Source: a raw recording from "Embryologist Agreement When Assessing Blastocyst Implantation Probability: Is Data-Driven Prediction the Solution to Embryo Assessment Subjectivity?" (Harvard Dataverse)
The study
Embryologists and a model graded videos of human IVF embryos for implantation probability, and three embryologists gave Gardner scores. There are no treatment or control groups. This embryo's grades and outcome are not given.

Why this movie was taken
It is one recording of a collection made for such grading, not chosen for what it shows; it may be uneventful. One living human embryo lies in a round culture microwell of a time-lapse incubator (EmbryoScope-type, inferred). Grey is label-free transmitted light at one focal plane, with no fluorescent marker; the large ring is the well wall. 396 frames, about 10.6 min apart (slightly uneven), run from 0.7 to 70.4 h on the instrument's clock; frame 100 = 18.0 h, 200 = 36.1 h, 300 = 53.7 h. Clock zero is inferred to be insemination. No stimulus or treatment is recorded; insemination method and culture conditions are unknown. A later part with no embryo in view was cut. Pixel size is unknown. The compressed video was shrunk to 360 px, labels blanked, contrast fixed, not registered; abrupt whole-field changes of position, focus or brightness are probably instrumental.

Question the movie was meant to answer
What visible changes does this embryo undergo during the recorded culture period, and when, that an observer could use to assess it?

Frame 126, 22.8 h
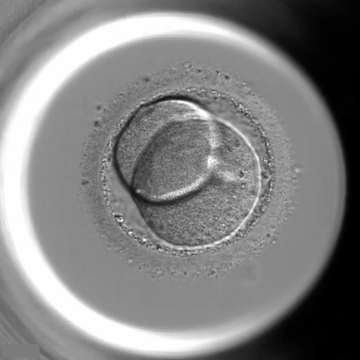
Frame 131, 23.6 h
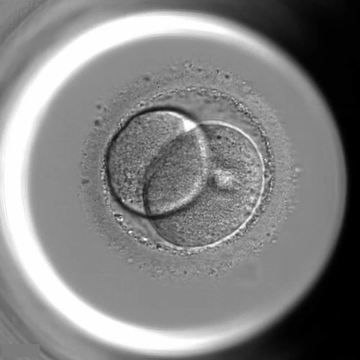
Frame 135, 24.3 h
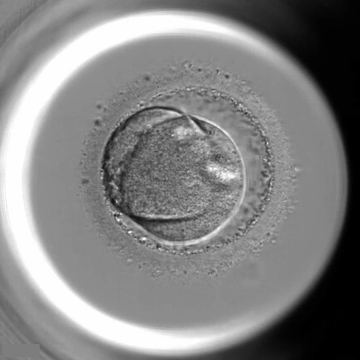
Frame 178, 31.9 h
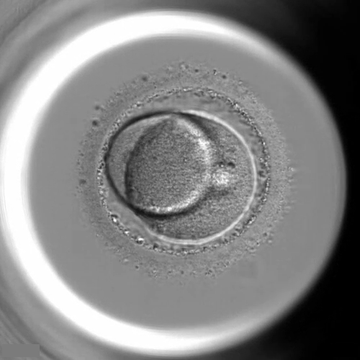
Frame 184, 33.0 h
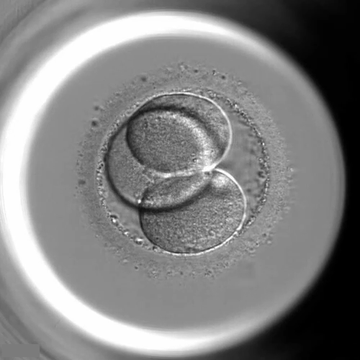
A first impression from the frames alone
Division order appears to follow blastomere size in two rounds, with the smallest cells still undivided at the end. Seen: the clearly larger two-cell blastomere divides first (33.0 h against 33.3 h). At four cells the polar-body-side cell, which looks widest, divides first (about 42.7 h). The two stacked cells, intermediate in width, follow at 44.6-44.8 h, and the smallest divides last (47.6 h). That smallest cell's two small daughters, the left-hand pair, show no clear division by 70.4 h, while the broad lower cells open the fourth round at 62.4-62.6 h. Known: in some other embryos, such as C. elegans, smaller early blastomeres cycle more slowly. Inference: the lineage lead and the late smallest cell may be one rule, in which less cytoplasm means a longer cycle, rather than two effects. One embryo and few divisions cannot separate size from inherited fate or chromosome content.

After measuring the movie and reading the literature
Bigger early embryo cell divides first, already known
In this one human embryo the larger of the first two cells divided about 20 minutes earlier, as already published for 57 of 83 embryos, and the smallest of the four cells divided last, but the sizes of the other cells overlap too much, or are too hidden, to show a size rule.

A human egg divides without growing, so an unequal cleavage leaves cells of different size. The claim is that size sets division order in this embryo. The decisive tests, volumes for every cell and chromosome content, cannot be run on a single-plane movie, and one of the four four-cell blastomeres could not be measured.

The first step is real, in 1 of 1 pair. The two cells measure about 124 and 104 px, and the larger finishes dividing at frame 184, the smaller at 186, about 20 minutes later.

At four cells, one end of the ranking holds. The left cell is smallest of the three measured (73 px, range 70-76) and divides last, about 14.3 h after it formed, against about 9.7-12 h for the others. The other end does not. The first to divide measures 94 px (88-96), but the front stacked cell is 87 (74-96), and the hidden cell could be about 101 px by conserved volume, yet divides about 2.1 h later than its sister.

The fourth round agrees coarsely with size, but not as first described. One cell of 74 px clearly divides at frame 352, and two others near 74-75 px probably or possibly divide near 360 and 366. Four cells of 54-65 px show no clear division by 70.4 h. Only the lower-left cell is distinctly small; its sister, at 61-65 px with a wide range, is no smaller than the undivided top and right cells. The sister may also change at frames 383-386. The first two of these divisions belong to one early lineage, so inherited timing explains them equally well.

Other recordings are mixed. At two cells, 1 of 3 is clearly larger-first, 1 of 3 is smaller-first by one frame and 1 of 3 is nearly equal. At four cells, FQPX_961 follows size among three measured cells, while in ETCT_526 the smaller-looking of two measured cells goes first, with overlapping ranges.

The solid part is published: PMC11151110 reports larger-first in 57 of 83 human two-cell embryos, smaller-first in 16, and no correlation between size difference and lag. Size-to-cycle laws are known in C. elegans and Xenopus. The dataset record mentions neither; its paper was not available.

Projection through one plane could have produced the order among the three larger four-cell blastomeres, but hardly the two-cell difference or the smallest four-cell blastomere.

My judgement: one example of a known two-cell tendency and one small late cell. Cause is untested, and a rule of less cytoplasm, longer cycle remains possible but undemonstrated.

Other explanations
Rivals are not mutually exclusive.
1) Inherited lineage timing, about 40% as main driver after the two-cell stage. For: the first and second fourth-round divisions are both in the daughters of the first-dividing four-cell blastomere, itself from the first-dividing two-cell blastomere; PMC11151110 cites Junyent 2024 for such persistence. Against: the stacked cells are of different lineages yet divide together (frames 251-253).
2) Chromosome error or damage in the small left cell, about 20%. For: unequal origin and about 14.3 h cycle against about 9.7-12 h. Against: it divides cleanly into two cells. No chromosome data; not testable here.
3) Projection artefact. It could have produced the order among the three larger four-cell blastomeres (about 70%) and the small differences among the 54-65 px cells. It is unlikely (under 5%) for the two-cell pair or the smallest four-cell blastomere, and volume balances there: two-cell sum is 1.04 of the zygote.
4) Instrument or frame-order artefact, under 3%: the well stays still and divisions are continuous across frames.

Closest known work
Nearest: PMC11151110 (opened), human EmbryoScope movies of 83 two-cell embryos from live births: larger first 57, same time 10, smaller first 16; no size-to-lag correlation. Same: the two-cell result and movie type. Left as new: only the four-cell and later extension, which is not established here.
PMC5081708 (opened, passages): division order by genealogy to 8 cells; size was not a variable in the passages read.
PMC7571684 (opened, passages): fourth-division order and inner cell mass; not related to cell size in the passages read.
PMC4309120 (opened, passages): cycle length against cell size in C. elegans, differing by lineage; describes a related law in Xenopus.

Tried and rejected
Changed on re-check: my first draft said both left cells were about 54 px and that the fourth round spoke against a size rule. Repeated fits put the upper-left cell at 61-65 px with a wide range, similar to the top and right cells, and put the dividing cells near 74 px, so I withdrew both statements.
Failed fits: hidden back cell at four cells; upper and right cells of ISLI_394 at four cells; whole size of the second lower cell just before it divides (78-120 px, unusable), so its size just after birth is used.
Undecided: a late division of the upper-left cell (frames 383-386). Volume budgets are warnings, not measurements.

